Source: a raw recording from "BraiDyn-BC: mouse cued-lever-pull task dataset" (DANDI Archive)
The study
The dataset pairs wide-field calcium imaging of the mouse dorsal cortex with behavioural measurements over 15 sessions of learning to pull a lever after a tone for water. The same mice were also imaged at rest and, after training, under anaesthesia during sensory stimulation.

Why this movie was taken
It is one of many recordings, from the sensory stimulation session, and was not chosen for what it shows. The mouse is a head-fixed, anaesthetised female (VG1-GC#122, VGluT1-Cre::Ai162, 178 days old) with GCaMP6s in excitatory neurons, imaged through the intact skull; the signal is population activity, not single cells. Left panel: blue-excited fluorescence, fixed contrast. Right panel: blue minus violet dF/F (brighter = more active), against each pixel's 25th percentile in the clip, -2.4% (black) to +29.1% (white); some blood-flow signal may remain on vessels. Olfactory bulbs at top, visual cortex at bottom, left hemisphere on the left. 199 frames cover 0 to 59.4 s, about 0.3 s each (9 raw frames averaged), an excerpt of a longer recording. Stimuli: right whisker pad 3.9-4.9 and 34.0-35.0 s; light flashes to the left eye 14.2-15.2 and 44.4-45.4 s; white noise 25.2-26.2 and 53.7-54.7 s. Spatial scale not recorded.

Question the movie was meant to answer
Does cortical activity change around each type of stimulus, and if so where and when, and what activity occurs between stimuli?

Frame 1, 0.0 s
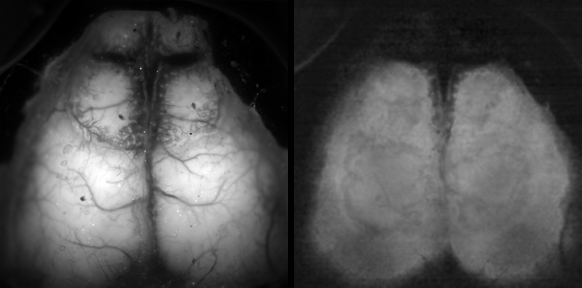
The dorsal cortex of an anaesthetised mouse is already active before any stimulus arrives. Its excitatory neurons carry GCaMP6s, which brightens when spiking and synaptic input raise calcium, so each patch sums many cell bodies, dendrites and axons, weighted toward superficial layers. Both hemispheres lie on either side of the midline sinus, with motor areas in front, somatosensory areas in the middle and to the side, and visual and retrosplenial areas behind; the surface vessels show because haemoglobin absorbs light.

Sensory signals normally reach these areas through the thalamus, and whisker and left-eye input should mainly drive the opposite hemisphere: left barrel cortex and right visual cortex. Noise should drive auditory cortex, at or beyond the lateral edge of view. The experiment asks whether such responses stand out from spontaneous activity.

Right now dF/F is moderately raised across both hemispheres, nearly symmetrically, and somewhat weaker in posterolateral, probably visual, cortex. No single sensory area stands out, and the first whisker stimulus is almost 4 s away, so this is ongoing activity. It probably belongs to a synchronised depolarised phase of the slow oscillation known under anaesthesia, but one frame cannot show a rhythm, and some residual blood-flow signal may contribute.

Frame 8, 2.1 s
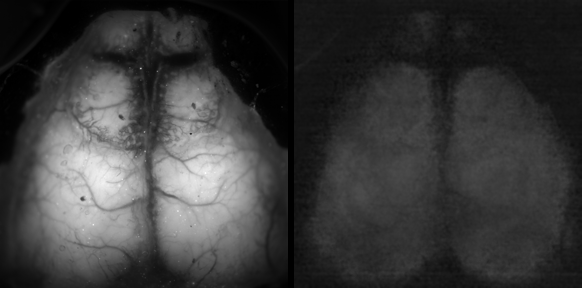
The cortex is finishing one spontaneous, bilateral wave of activity, all before the first whisker stimulus. Excitatory neurons in both hemispheres grow more active together, strongest in medial frontal and central somatosensory cortex, with mean dF/F peaking near 0.9 s. Anterolateral frontal cortex peaks first, around 0.6 s, while posterolateral, probably visual, cortex stays weaker and peaks between 0.9 and 1.2 s, so the posterior networks join late. The signal then drops steeply, reaching about a quarter of its peak by 2.1 s, with the parietal areas still clearly above baseline.

This rise and collapse strengthens the depolarised-phase reading. Recurrent and callosal excitation probably recruits both sides, then neurons hyperpolarise and stop firing, the two hemispheres together. GCaMP6s unbinds calcium slowly, so spiking probably ended before the signal did.

The olfactory bulbs brighten faintly as the cortical wave peaks and stay so as it fades, which could be a delayed partner of the wave, a rhythm of their own or residual blood-flow signal. One cycle does not establish periodicity.

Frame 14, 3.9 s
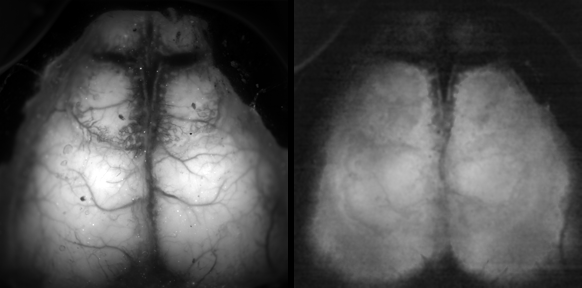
A second spontaneous wave sweeps the cortex and is still growing as the whisker stimulus starts. The remains of the first wave fade until excitatory neurons are quietest around 2.7 s. At 3.0 s a focus appears in left medial parietal cortex, probably hindlimb or trunk somatosensory cortex, with a fainter partner at the matching site on the right. By 3.3 s the surrounding cortex is joining in, and by 3.6 s both hemispheres are active out to the frontal and posterior margins, with posterolateral cortex again weaker.

The ignition precedes the whisker stimulus by about 0.9 s, so touch cannot have triggered it. A locally excitable network probably escapes the silent phase first, then recruits its neighbours through recurrent connections and the other side through the callosum, though shared thalamic drive is possible. The recurrence supports a slow oscillation, and any whisker response in left barrel cortex must now be separated from this rising background.

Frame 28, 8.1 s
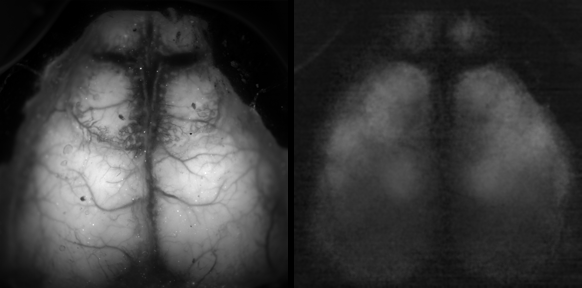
Left barrel cortex may respond to the right-whisker stimulus, but any response rides on a spontaneous wave. At 4.2-4.5 s, during stimulation, excitatory neurons in a left posterolateral somatosensory patch are about 3-4% dF/F more active than the matching right side, as expected for crossed whisker input through the thalamus. The patch was already rising by 3.9 s, however, and the same site exceeded its right partner by as much in the unstimulated wave at 0.9 s, so this single trial is suggestive only.

The first surge partly subsides by 5.1 s, sparing frontal and anterolateral cortex, which keeps strengthening to about 5.4 s. Both hemispheres then re-activate by 6.0 s, about a second after stimulation ends, most strongly in right medial parietal cortex by 6.6 s. This may be a rebound or simply another spontaneous cycle.

Shutdown is staggered: by 7.5 s posterior and medial cortex have dimmed, while anterolateral cortex and the paired parietal foci stay active, fading by 8.1 s, so local networks probably leave the depolarised phase at different times. The olfactory bulbs brighten gradually while the cortex is active and stay bright, the right especially, as it quiets.

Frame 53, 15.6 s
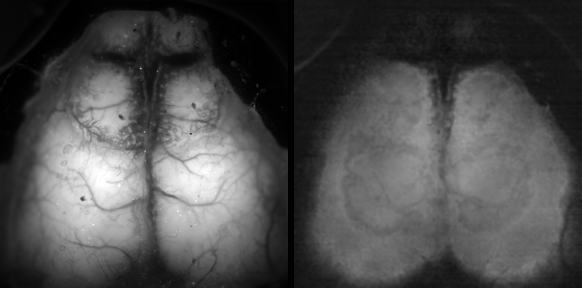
The cortex runs one more spontaneous wave, falls into its longest silence so far, and is then woken from its visual end as the left eye is lit. At 8.4 s, with frontal activity still fading, paired patches beside the posterior midline brighten, the right more, and a new wave fills both hemispheres by 9.0 s. Activity has mostly gone by 10.5 s, and dF/F stays at or below baseline from 12.0 to 14.1 s, consistent with prolonged hyperpolarisation and loss of recurrent drive.

At 14.4 s, just after flash onset, right posterior, probably visual, cortex alone begins to rise. By 14.7 s it is about three times as active as the left posterior cortex that now joins it, and a medial band extends forward. Activity then runs from back to front, reaching anterolateral frontal cortex last, and both hemispheres are almost evenly active by 15.6 s.

A contralateral start within a few hundred milliseconds is what crossed left-eye input through the thalamus should give. The flash therefore probably tipped a rested network into a wave; in other anaesthetised mice, visually evoked waves likewise start posteriorly and travel forward [PMC9722264]. A coincident spontaneous wave remains possible with one trial.

The olfactory bulbs stay bright past 9.3 s and fade during the cortical silence, so they do not simply mirror cortex.

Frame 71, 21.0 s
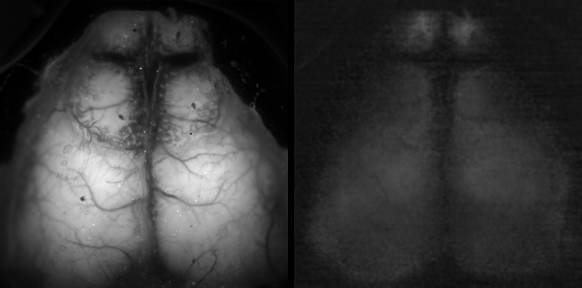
The cortex completes the strong wave that began in right visual cortex at the flash, then runs a second with no stimulus, and is falling quiet again. Between 16.2 and 16.8 s excitatory neurons are highly active across both hemispheres, with bright patches in posterior, probably visual, cortex on both sides, the left at least as strong as the right. Crossed input can explain the right-sided start, but not this late bilateral peak more than a second after flash offset. Recurrent and callosal excitation probably sustain it, helped by a long preceding silence that let synapses and excitability recover.

Activity nearly collapses by 18.3 s, restarts beside the midline in medial frontal and medial parietal cortex after 18.6 s, is broad again by 19.2 s and fades by 21.0 s. The two peaks are about 3 s apart, which supports a slow oscillation. In both declines, posterior cortex dims before the paired medial parietal foci, which probably sustain recurrent firing longer.

The olfactory bulbs brighten from about 16 s through cortical activity, collapse and renewed activity, and stay bright as the cortex quiets at 21.0 s, strengthening the case for partly independent dynamics.

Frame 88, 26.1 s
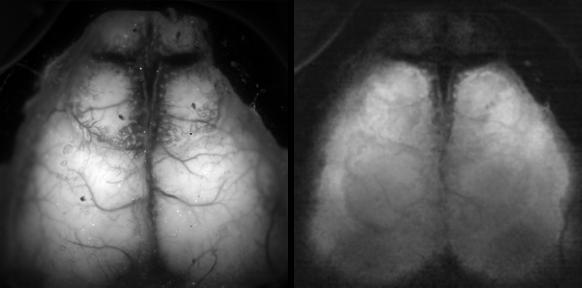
The cortex falls silent, then launches a strong wave from the front that is already global when the noise begins. The paired medial parietal foci are again the last to fade, faintly visible at 21.9 s, and excitatory neurons are quiet everywhere at 22.8 and 23.4 s. At 24.0 s anterolateral frontal cortex ignites on both sides almost equally, and by 24.9-25.2 s activity fills both hemispheres. Waves can therefore start in different places, since the 3.0 s wave began in parietal cortex and the 14.4 s wave in right visual cortex. About 6 s separates this wave from the one at 19.2 s, so the cycle is irregular.

Ignition precedes the noise by about 1.2 s, so sound did not start it. During the noise the cortex divides: anterolateral frontal neurons keep gaining activity, while parietal, retrosplenial and posterior cortex lose up to half of theirs by 25.8 s, then begin to re-activate at 26.1 s. Sharp edges around the weakened parietal territories suggest that recruitment and shutdown respect areal borders. The lateral margins show no rise of their own at noise onset, so no auditory response can be separated out, and the posterior dip cannot be assigned to sound because staggered shutdown also occurred without it.

The olfactory bulbs, bright at 21.9 s, fade before the cortex reactivates.

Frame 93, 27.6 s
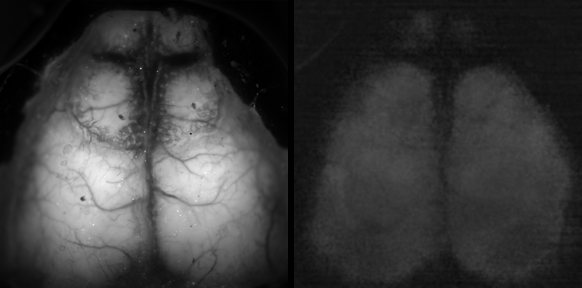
The parietal and posterior cortex fires again, then nearly the whole dorsal cortex shuts down within about a second. These regions were already active at 25.2 s, dipped during the noise, and began a second surge before the noise ended. At 26.4 s they are near their peak while frontal cortex is still at its brightest. By 26.7 s frontal activity is falling faster than parietal and posterior activity, so the signal is almost even, although right posterolateral, probably visual, cortex still lags in strength.

Sustained frontal firing probably re-excites posterior networks that had briefly dropped out, and the frontal networks, active longest, then tire. Both hemispheres dim together, leaving a weak residue at 27.6 s that may be calcium still unbinding from GCaMP6s. A small left lateral patch stays slightly brighter through 27.0 s, but it was already bright before noise offset, so it is no clear auditory response.

The olfactory bulbs, faintly bright during the wave, fade slowly alongside the cortex this time.

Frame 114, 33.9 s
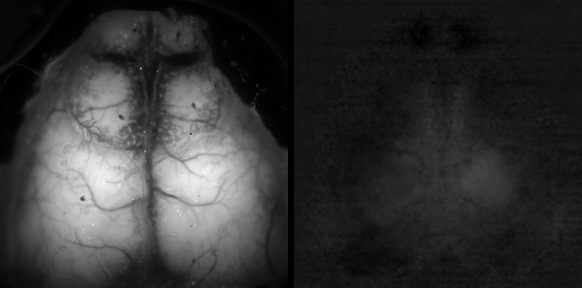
The cortex passes through its longest silence so far and starts to reactivate just before the whisker stimulus, so spontaneously. The residue from the last wave has almost gone by 28.8 s. Excitatory neurons then stay quiet through 33.3 s, while dF/F sinks below baseline in both hemispheres but not along the neuron-free midline sinus. With recurrent firing absent, calcium and GCaMP6s probably relax towards their floor, although incompletely corrected blood-volume changes could deepen the slow decline.

At 33.6 s a small focus ignites in right medial parietal cortex, before touch begins. By 33.9 s it is stronger, with a weaker left partner and faint activity along medial cortex towards the front. Besides preceding the stimulus, the focus is on the same side as the stimulated whiskers and medial to barrel cortex, so it is not a direct whisker response. The same paired site started the 3.0 s wave, then led by the left, so the leading hemisphere can switch.

The olfactory bulbs fall below baseline and stay there as cortex reignites.

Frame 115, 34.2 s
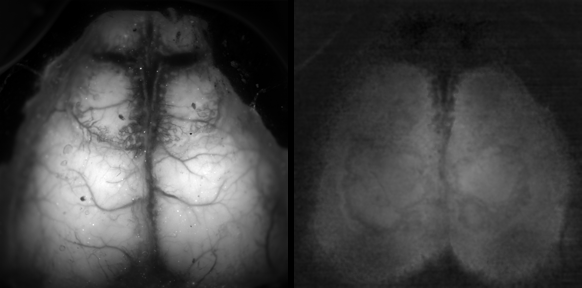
The parietal focus becomes a whole-cortex wave as whisker stimulation begins. Excitatory neurons are now moderately active across both hemispheres out to the frontal and posterior margins. Right medial parietal cortex, where the wave ignited, remains strongest, and posterolateral, probably visual, cortex is again weaker on both sides.

Recurrent and callosal excitation probably recruits the rest of a network rested by the long silence. Spread took about 0.6 s from the first sign at 33.6 s, the same as the 3.0 s wave, so nothing suggests that whisker-driven thalamic input hastened it.

A patch at the posterolateral edge of left parietal cortex could include barrel cortex. It was already faintly visible at 33.9 s, however, and is barely more active than the matching right side, so a crossed whisker response cannot be separated from the wave. The olfactory bulbs stay below baseline, so they are not recruited with cortex.

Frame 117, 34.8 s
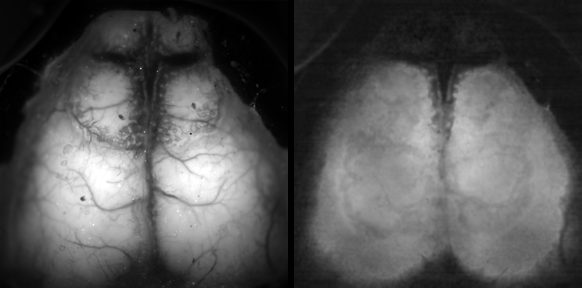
The cortex-wide wave keeps strengthening through most of the whisker stimulus, and no separate whisker response clearly emerges. Excitatory neurons in both hemispheres become much more active by 34.5 s and again by 34.8 s. Because GCaMP6s rises slowly and sums calcium from successive spikes, this probably reflects sustained firing after a fast recruitment rather than continued spread.

The right parietal focus stands out less as its surroundings catch up, and posterolateral, probably visual, cortex brightens but still lags on both sides. Medial frontal cortex beside the midline also becomes strong on both sides.

Left medial parietal cortex stays weaker than the right, but lateral somatosensory cortex is about equal on the two sides. The left posterolateral site, where right-whisker input should arrive, is about 2% dF/F above its right partner by 34.8 s. The first whisker trial gave a similar excess at this site, but so did waves without touch, as at 0.9 and 19.5 s, so this is a weak hint. A crossed response could also be masked, since thalamic input reaching an already depolarised network may add little.

The olfactory bulbs, still below baseline at 34.5 s, begin to recover by 34.8 s, well behind cortex.

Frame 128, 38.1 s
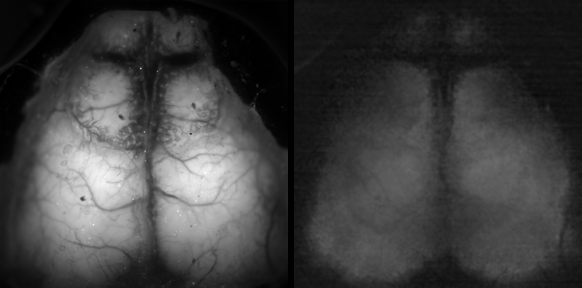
The wave outlasts the whisker stimulus by about 2 s, shifts backward, then shuts down across the cortex. At 35.1 s, as touch ends, the left posterolateral somatosensory site briefly stands about 4% dF/F above its right partner; this fades by 35.4 s, and lateral somatosensory cortex is then clearly stronger on the right. The brief excess fits crossed whisker input but is no larger than in some unstimulated waves.

Medial frontal neurons become strongly active on both sides by 36.0 s. By 36.6 s anterolateral frontal cortex is dimming while the paired medial parietal foci grow, and they reach the highest dF/F of the wave by about 36.9 s, as posterior cortex also brightens. The right focus regains its prominence and the left nearly matches it.

Frontal cortex again fades before parietal and posterior cortex, as near 27 s, although this wave began in parietal cortex, so shutdown order need not mirror the ignition site. Parietal networks probably sustain recurrent firing after frontal ones tire. The late, bilateral peak medial to barrel cortex is not a direct whisker response, though touch might have prolonged the wave.

Both hemispheres then dim sharply by 37.5 s, leaving a weak parietal and posterior residue at 38.1 s, partly slow GCaMP6s decay. The olfactory bulbs brighten from about 35 s, peak near 36.6 s and fade more slowly than the cortex.

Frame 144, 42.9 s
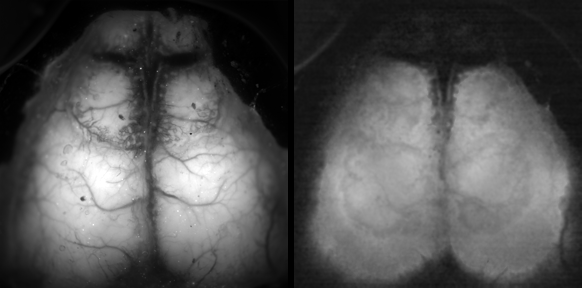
The cortex falls silent for about 1.5 s, then launches another front-led wave with no stimulus. The parietal and posterior residue is nearly gone by 39.0 s, and by 40.5 s excitatory neurons are quiet except for a very faint left lateral patch, so small local activations can occur without touch or sound. From 41.1 s, clearly by 41.4 s, a band of anterolateral frontal cortex ignites equally on both sides while parietal and posterior cortex stay silent. By 42.0 s activity fills both hemispheres, weakest in posterolateral, probably visual, cortex, and by 42.9 s it is much stronger, with bright parietal patches on both sides.

This repeats the anterolateral start at 24.0 s, so that site is probably a second recurring initiation zone. Near-simultaneous ignition suggests fast callosal coupling or shared subcortical drive. A strong, quickly global wave after so short a silence shows that neither touch nor a long rest is needed.

The flash is still 1.5 s away, so it may again meet an active cortex. The olfactory bulbs stay faintly active through cortical silence.

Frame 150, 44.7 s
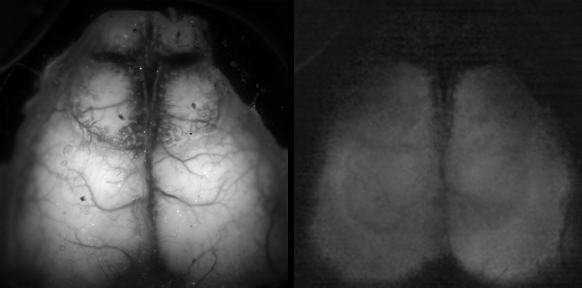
The front-led wave peaks and shuts down before the flash, and right posterior, probably visual, cortex then responds as the flash begins. Medial frontal and lateral somatosensory neurons strengthen through 43.2 s. Anterolateral frontal cortex, where the wave ignited, has passed its peak by 42.9 s and fades while the paired medial parietal foci grow, peaking around 43.8 s with the right stronger. This front-to-back handover has now recurred in several waves. Signal falls across both hemispheres by 44.1 s, so the flash at 44.4 s did not end the wave.

Between 44.4 and 44.7 s, right posterior cortex gains activity while its left counterpart and the rest of the cortex keep falling. It becomes nearly as bright as the parietal foci, although it was among the weaker areas at the peak. A real rise argues against merely slow local shutdown. Crossed left-eye input through the thalamus would produce this, and the first flash was followed by a rise in the same place after a similar delay, so a visual response is likely.

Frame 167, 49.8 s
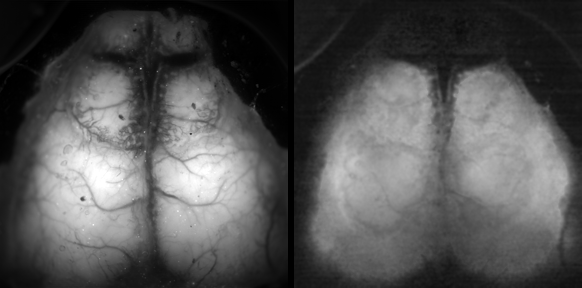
Visual cortex becomes active on its own in both hemispheres while the rest of the cortex falls silent, the clearest local stimulus-linked event so far. Left posterior cortex joins the right by 45.0 s, during the flash, about 0.3 s behind it. The right then dips briefly after the flash while the left condenses into a compact posterolateral patch. Both strengthen again to about 46.2-46.5 s, at roughly 13-15% dF/F, and fade through 48.0 s.

Crossed left-eye input explains the early right response. The left patch may reflect uncrossed input, callosal drive to the binocular zone, which is known to boost ipsilateral-eye responses [PMC4144898], or light reaching the other eye. The second, bilateral peak about 1 s after flash offset suggests sustained recurrent firing, a rebound or a response to light offset, plus slow GCaMP6s. The flash did not launch a cortex-wide wave, unlike the first, probably because it arrived as a wave was ending; in other anaesthetised mice, slow waves leave a refractory period of about 2 s [PMC9722264].

At 48.3 s a new wave starts in medial parietal and retrosplenial cortex, not visibly spreading from the visual patches, and is global by 48.9 s. At 49.8 s it is strong everywhere but weaker posteriorly, perhaps because visual networks are tired, though they lagged before without a flash.

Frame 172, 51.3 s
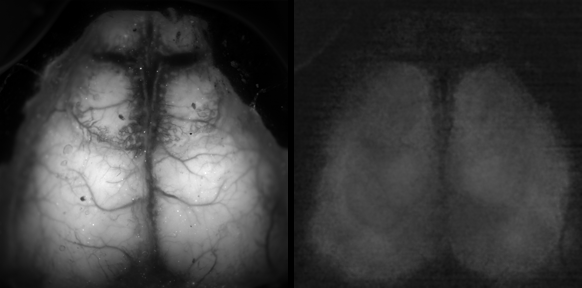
The global wave peaks and then shuts down across the whole cortex within about a second, with no stimulus present. Excitatory neurons reach their highest dF/F at 50.1 s, especially in lateral somatosensory cortex on both sides. By 50.4 s frontal and anterolateral parietal cortex are dimming, while posterolateral, probably visual, cortex holds or gains signal, the left more clearly. Visual networks were therefore recruited late, which weakens my suggestion that the flash response had tired them.

As the signal falls through 51.0 s, the paired medial parietal foci stand out again, the right stronger, and posterolateral patches persist beside them on both sides. Both leave a weak residue at 51.3 s, partly slow GCaMP6s decay. Posterior cortex dimmed first in some earlier waves, so shutdown order varies. Because bilateral posterior activity can also end a wave without a flash, the 16.5 s patches are weaker evidence for a visual response, whereas the isolated event after the second flash remains distinct.

The olfactory bulbs recover faintly as cortex quiets.

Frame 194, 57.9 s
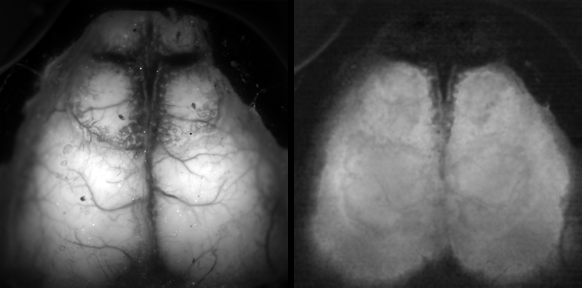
The cortex stays largely silent through the noise stimulus, with one small possible auditory response, then launches a front-led wave about 2 s after the noise ends. Excitatory neurons are quiet by 52.5 s, and dF/F sinks below baseline through 55.8 s, again less along the midline sinus. This is a cleaner test than the first noise, which met an active wave.

At 54.0 s, about 0.3 s after noise onset, a compact spot at the left posterolateral margin brightens by about 1% dF/F, with a fainter rise at the right edge, and fades after 54.6 s. Auditory cortex should lie at this edge, so this may be its visible rim. The rise is tiny, however, and a left lateral flicker of similar size occurred at 40.5 s without sound, so one trial leaves it a candidate. The noise did not recruit the rest of the dorsal cortex.

From 56.4 s, clearly by 56.7 s, anterolateral frontal cortex ignites on both sides while parietal and posterior cortex remain silent, a third start from this site. The delay argues against direct triggering by sound. By 57.9 s both hemispheres are strongly and almost evenly active, with posterior, probably visual, cortex weaker, as recurrent excitation probably carries the wave backward. The olfactory bulbs fall below baseline during the silence and only begin recovering after cortex reactivates.

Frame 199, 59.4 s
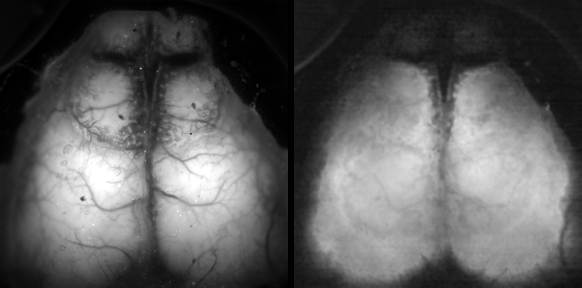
The unstimulated wave peaks, hands over from front to back, and is starting to shut down as the recording ends. Excitatory neurons grow more active across both hemispheres through 59.1 s, most intensely in a compact left lateral patch, probably lateral somatosensory cortex, with a broader, weaker right partner. The patch peaks more than 4 s after the noise ended, too late for a direct sound response. It also shows that left lateral somatosensory cortex can outdo the right with no touch, which weakens the case for whisker responses. Anterolateral frontal cortex, where the wave ignited, is already dimming by 58.8 s, while medial parietal cortex peaks near 59.1 s, slightly more strongly on the right. By 59.4 s signal is falling broadly, but parietal and posterior cortex remain active.

Recurrent firing probably persists longer in parietal networks while frontal ones tire. The olfactory bulbs brighten slightly, lagging cortex.

Across this excerpt, spontaneous bilateral waves dominate. Both flashes were followed within about 0.3 s by a rise in right visual cortex, the clearest stimulus response, whereas whisker and noise responses remain unresolved.

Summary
Under anaesthesia, excitatory neurons of the dorsal cortex alternate between bilateral active waves and near-silence, at irregular intervals of about 3-10 s. This fits a slow form of the known slow oscillation, whose reported range is 0.1-4 Hz [PMC7900541]. Recurrent and callosal excitation probably spreads each wave, with shared thalamic drive possible; fatigue and hyperpolarisation probably end it. A wave was under way at 0 s, and the last was still subsiding at 59.4 s. The longest silence ran from about 28.8 to 33.3 s.

Waves began in paired medial parietal cortex (3.0, 33.6 s), anterolateral frontal cortex (24.0, 41.1, 56.4 s), posterior midline cortex (8.4 s), medial parietal with retrosplenial cortex (48.3 s) and, at the first flash, right visual cortex (14.4 s). Frontal activity often faded before parietal activity, as near 27, 36.6, 43.8 and 59 s, although posterior cortex dimmed first in some waves. After the second flash, visual cortex was active on both sides while the rest was quiet (45.6-48.0 s). Slow GCaMP6s decay stretches each apparent shutdown.

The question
The movie answers this partly. Activity between stimuli is clear: spontaneous bilateral waves dominate, for example at 19.2, 42.9 and 50.1 s.

Light gives the best evidence of a response. Right posterior, probably visual, cortex, opposite the lit eye, rises first after both flashes, at 14.4 and 44.7 s, within about 0.3 s of onset. The first flash met a silent cortex and was followed by a wave running from back to front. The second met a fading wave and stayed local, with both visual areas peaking near 46.5 s.

Whisker responses are unresolved. In both trials a left posterolateral somatosensory site briefly exceeded its right partner by 3-4% dF/F (4.2 and 35.1 s), but on waves that began before touch, and unstimulated waves show equal asymmetries (0.9, 19.5 s). The first noise met an active cortex (25.2 s). The second was followed at 54.0 s by a rise of about 1% at the left posterolateral margin, possibly the rim of auditory cortex, but similar flickers occur without sound. Two trials each cannot exclude coincidence.

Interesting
1. Waves repeatedly start in two paired regions, and the leading hemisphere of the parietal pair switches. These may be excitable hubs with shared or callosal drive. I am fairly confident of the recurrence, not the cause. Longer recordings with faster sampling could map initiation; silencing one hub or the callosum would test its role.

2. The same flash seems to have had two outcomes: a cortex-wide wave after about 3 s of silence, and a local, later bilateral visual response when a wave had just ended. A refractory period of about 2 s after slow waves, reported in other anaesthetised mice [PMC9722264], would explain this. I am fairly confident of the right-sided start both times, less so of the refractory explanation. Flashes timed to different wave phases, with the other eye shielded, would test it.

3. The olfactory bulbs tend to follow the cortex by about 1 s, but also drift over many seconds and can stay bright through cortical silence. Breathing under anaesthesia, at 2-4 Hz [PMC7378796], is too fast to appear at 0.3 s per frame, so these are not single breaths; slow changes in breathing depth, shared brain state or leftover blood-flow signal could contribute. My confidence is low. Recording respiration and bulb electrical activity, with GCaMP-negative controls, would separate these explanations.

